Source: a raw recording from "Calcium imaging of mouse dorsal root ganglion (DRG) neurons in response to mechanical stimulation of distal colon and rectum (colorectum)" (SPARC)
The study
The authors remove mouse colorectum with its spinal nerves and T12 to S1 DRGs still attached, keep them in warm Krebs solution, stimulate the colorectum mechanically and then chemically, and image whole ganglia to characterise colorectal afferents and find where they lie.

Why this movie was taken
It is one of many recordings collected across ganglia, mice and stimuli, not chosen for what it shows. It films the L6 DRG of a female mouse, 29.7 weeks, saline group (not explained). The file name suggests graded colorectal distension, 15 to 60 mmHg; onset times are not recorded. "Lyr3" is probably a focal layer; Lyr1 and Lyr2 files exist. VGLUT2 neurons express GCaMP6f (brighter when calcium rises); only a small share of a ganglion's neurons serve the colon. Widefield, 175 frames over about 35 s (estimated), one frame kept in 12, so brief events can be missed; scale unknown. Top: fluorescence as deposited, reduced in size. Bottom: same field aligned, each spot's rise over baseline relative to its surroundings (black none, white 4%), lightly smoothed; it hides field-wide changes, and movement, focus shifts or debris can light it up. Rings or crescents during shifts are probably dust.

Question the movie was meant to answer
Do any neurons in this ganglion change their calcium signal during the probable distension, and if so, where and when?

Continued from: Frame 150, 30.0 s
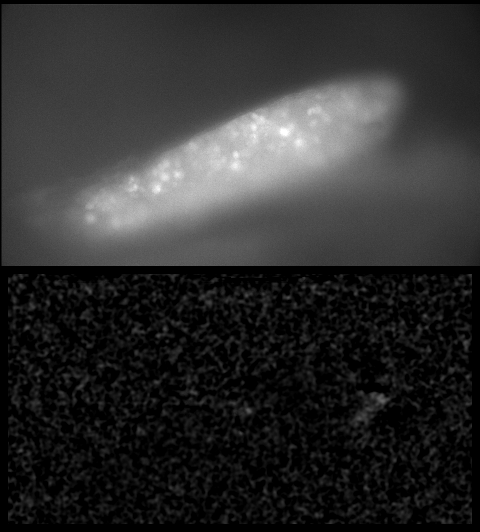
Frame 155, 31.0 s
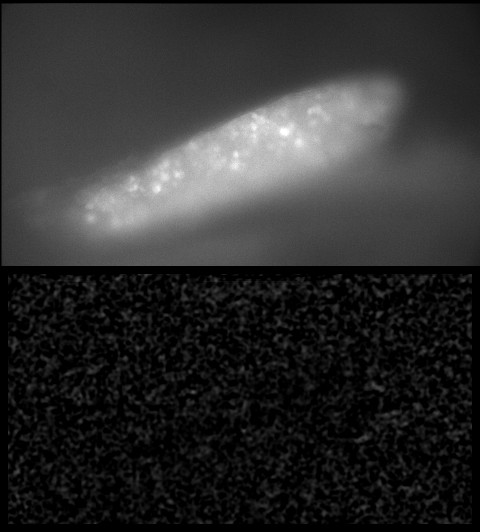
The small spot near the upper margin fails the test set at 30.0 s, so it gives little evidence of another neuron firing. It holds at 30.2 s, is only a trace by 30.4 s and is lost by 30.6 s, instead of growing or outlasting the blunt-end patch. The patch follows almost the same course, strongest at 30.2 s and nearly gone by 30.6 s, so one small tissue movement could explain both. One or a few spikes could produce such a weak, brief calcium rise, but the shared timing makes it inseparable from displacement.

The blunt end then shows a short bar at 30.8 s and fragments by 31.0 s, repeating the patch-to-bar order seen early on. That suggests this region keeps moving along a similar path, rather than holding neurons that fire in turn. The mid-ganglion neuron stays quiet, and no focused soma now shows detectable calcium entry.

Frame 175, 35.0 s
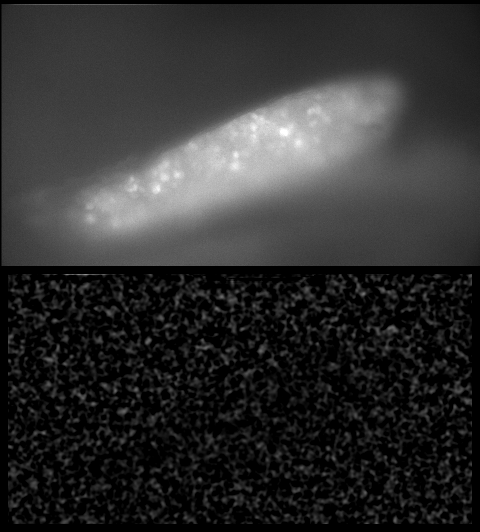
The ganglion ends the recording without a convincing neuronal response, and without moving: it keeps the position it reached by 29.8 s. One tiny speck near a mid-ganglion soma stands out at 33.6 s, but it barely exceeds the noise and does not grow, so it could be a spike or two or mere fluctuation. The blunt-end bar holds from 31.6 to 32.4 s, is gone by 33.0 s and returns at 34.4 s beside its dark flank with no focused soma following, so this local movement neither reliably triggers nor mimics firing. The stronger grain at 35.0 s covers tissue and bath alike, so it is noise rather than calcium.

Overall, the quiet after the last shift fits the pattern of the whole recording. Four outward shifts, each held for about 5 s, were each followed within a second by firing in the mid-ganglion neuron, and the first two also by the upper-margin neuron; one or two out-of-focus cells may have joined. Such sparse responders suit the few colorectal afferents expected here. If the shifts mark the four pressure steps, distension probably drove most of this firing, though the small rise near 2.6 s and the burst at 23.1 s show that the mid-ganglion cell can also fire between steps.

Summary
The L6 ganglion houses sensory somata whose peripheral branches include a few to the colorectum. Stretch-gated channels in gut endings can start spikes; those invading the soma admit calcium, brightening GCaMP6f until pumps and buffers clear it.

The ganglion moved outward four times and held each position for about 5 s (4.8 to 9.5, 11.3 to 16.1, 17.9 to 22.5 and 24.3 to 29.2 s), each further than the last, from under half to about one soma diameter. One mid-ganglion neuron brightened within a second of every shift: from 5.2 to 8.4 s, 11.7 to 15.3 s, in bursts from 18.7 to 22.5 s, and from 24.7 to 29.6 s. Peaks were about 4% in the first three and over 7% in the last, always at one spot, so this is one cell. It decayed largely or wholly before the ganglion moved back. It also gave a tiny rise at 2.6 s and a burst at 23.1 s, outside the held shifts. An upper-margin neuron signalled with the first two shifts only, in bursts up to about 15.5 s. Two broad, faint rises may be out-of-focus cells. Most focused neurons stayed quiet.

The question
Yes, probably. Two neurons in this layer changed their calcium signal during the probable distensions: one in mid-ganglion at all four, one at the upper margin at the first two. The 12.9 s frame shows both, and 24.5 to 29.2 s shows the largest response.

Pressure was not recorded, so the shifts are an indirect clock. They match the four 5-s steps (15, 30, 45, 60 mmHg) of a similar preparation (PMC6513768). The ganglion's two other recordings shift at nearly the same times, and another mouse's L6 recording has four similar shifts; a mucosal-shear recording lacks the pattern. In the Lyr2 recording both cells respond again with the first two shifts. Weak, deep or ganglion-wide responses are not excluded.

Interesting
1. The mid-ganglion cell answered even the smallest shift, as a low-threshold afferent should. Moderate confidence. Its largest signal came last, but not in Lyr2, so grading by pressure is uncertain. Full-rate traces with recorded pressure would test it.

2. The upper-margin cell dropped out after two shifts. It may have adapted or desensitised, but a dust shadow over its site and focus could hide small responses. Low to moderate confidence. Randomised pressure steps at fixed focus would test it.

3. The faint third site, rising during the first two shifts here, is a compact, soma-sized spot in Lyr2 that rises with the later three. It is probably a real neuron; its differing pattern may reflect focus or separate trials. Moderate confidence. Imaging the layers together would test it. The recurring blunt-end movement is separate, as it occurs with the ganglion at rest.

